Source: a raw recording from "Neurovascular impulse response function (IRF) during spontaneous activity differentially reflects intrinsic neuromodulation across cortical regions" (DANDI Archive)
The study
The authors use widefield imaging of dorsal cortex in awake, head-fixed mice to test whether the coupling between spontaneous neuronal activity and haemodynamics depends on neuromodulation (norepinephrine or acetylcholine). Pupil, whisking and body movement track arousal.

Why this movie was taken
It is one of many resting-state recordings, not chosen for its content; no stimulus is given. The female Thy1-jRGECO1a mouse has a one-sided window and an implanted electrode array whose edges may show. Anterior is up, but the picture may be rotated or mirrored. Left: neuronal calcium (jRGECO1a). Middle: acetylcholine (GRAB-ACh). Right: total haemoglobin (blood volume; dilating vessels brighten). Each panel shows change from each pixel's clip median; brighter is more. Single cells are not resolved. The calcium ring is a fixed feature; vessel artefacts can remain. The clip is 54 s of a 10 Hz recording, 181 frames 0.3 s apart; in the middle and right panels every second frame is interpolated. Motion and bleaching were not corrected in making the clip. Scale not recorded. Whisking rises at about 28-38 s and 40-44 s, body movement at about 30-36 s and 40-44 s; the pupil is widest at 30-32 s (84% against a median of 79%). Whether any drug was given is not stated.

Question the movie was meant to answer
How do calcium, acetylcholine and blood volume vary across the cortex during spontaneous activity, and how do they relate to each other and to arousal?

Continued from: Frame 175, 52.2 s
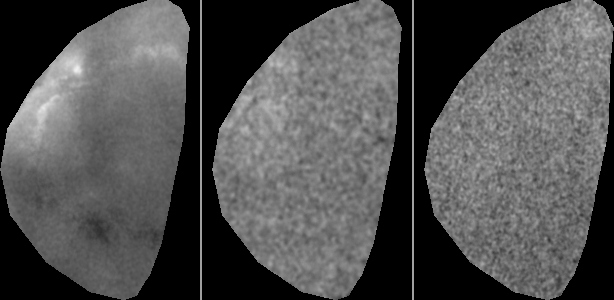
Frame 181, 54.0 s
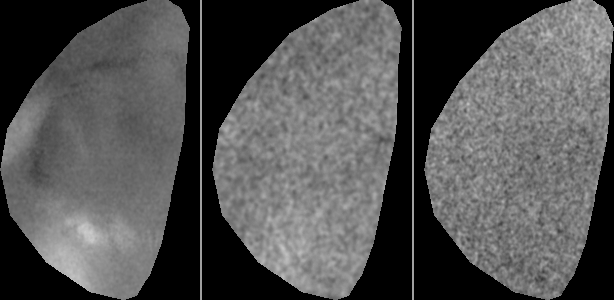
Quiet wakefulness persists to the clip's end, with no listed whisking or movement, as pyramidal networks again pass activity from lateral to posterior cortex. The anterolateral burst shrinks to the rim at 52.5 s and falls below median by 52.8 s. Lateral, probably barrel or other somatosensory, cortex then fires strongly at 53.4 s, subsides within 0.3 s, and is partly suppressed as a posterior, probably visual, population activates at 54.0 s. Recurrent excitation ended by inhibition, or alternating thalamic drive, could produce this; the fixed ring exaggerates the lateral arc.

Acetylcholine is raised laterally and centrally at 53.4 s and weakly posteriorly at 54.0 s, following calcium in non-interpolated frames. Such fast matching could be crosstalk, local release or both.

Blood volume is mildly raised anteromedially from 52.5 s to the end while the rest of the cortex stays slightly low, compatible with delayed coupling to the anterior calcium at 52.2 s. The clip ends 0.6 s after the lateral burst, too soon to test whether it or the posterior one is followed by filling.

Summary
Pyramidal networks of the dorsal cortex pass brief, spontaneous bursts between regions, and blood volume follows their summed activity in quiet but not during arousal. In quiet wakefulness (0-28 s), lateral (probably somatosensory) and posterior (probably visual) populations often alternated, with widespread calcium pauses near 3.6, 9.6, 24.0, 25.2 and 26.7 s. Local inhibition or separate thalamic drives could explain this. Blood volume followed calcium by about 1.2 s; posterolateral vessels, probably arterioles, brightened after the 0.6-1.5 s bursts and about 1 s after the 21.3 s posterior burst, and volume peaked near 25.2 s.

During whisking and movement, calcium rose across the cortex together, and acetylcholine surged at about 33.0, 36.6 and 43.2 s, strongest anteriorly, plausibly through basal forebrain release followed by cholinesterase clearance. Blood volume fell to a low 0.6-1.2 s after each peak, then at least partly recovered, suggesting arousal-linked constriction outweighing local dilation. From 46 s, quiet activity resumed without broad acetylcholine surges. The fixed ring exaggerates calcium edges by roughly a third, and vessel artefacts contaminate acetylcholine.

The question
The movie answers partly. Calcium varies fastest and most locally. In quiet, blood volume tracks calcium averaged over about a second, 1.2 s later (correlation 0.78), so single brief bursts may pass unanswered (9.9 s). At 28-46 s that relation reverses (-0.61), and from 46 s it is weak (0.36), over short stretches. The regional pattern of acetylcholine follows that of calcium without measurable delay (for example 9.0, 21.0 and 40.2 s), by about 0.15% per 1% of calcium. Crosstalk contributes: in a comparable imaging system jRGECO1a supplied 3-9% of the green signal (PMC11177117). In a norepinephrine-sensor recording from another mouse the local match was much weaker, so local release is also plausible. Broad acetylcholine surges occur during arousal, with cortex-wide calcium. Two arousal bouts, no norepinephrine signal here, interpolation, and haemoglobin or motion contamination (36.0 s) prevent showing that acetylcholine changes the coupling.

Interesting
1. Blood volume fell after three successive acetylcholine surges, although calcium was high. A shared arousal signal, perhaps noradrenergic, could constrict vessels as acetylcholine is released; norepinephrine is known to constrict (PMC10352318). The sequence is moderately certain, and another recording of this mouse shows volume falling around acetylcholine peaks, but in recordings from two other mice volume was high at such peaks, so it is not a general rule. Reduced haemoglobin absorption may enlarge the peaks but cannot time them. Test with a ligand-insensitive GRAB sensor, norepinephrine imaging, and adrenergic or muscarinic blockade.

2. The posterior burst at 21.3 s was followed by vessel filling, but the one at 36.3 s, during whisking, was followed by a fall. Arousal could override local dilation, though the later burst was only about a third as strong and was not repeated. Confidence is low. Test by evoking matched optogenetic bursts across arousal states while measuring arteriole diameter.

3. Calcium paused broadly near 9.6 and 25.2 s, then recovered region by region (9.9-10.5 and 25.5-26.4 s), whereas the pause at 24.0 s ended in one cortex-wide surge at 24.3 s. These could be brief cortical down-states with separate or shared thalamic restarts. The pauses are fairly certain, the mechanism is not. Test with the implanted electrodes, if usable, plus thalamic recording and silencing.

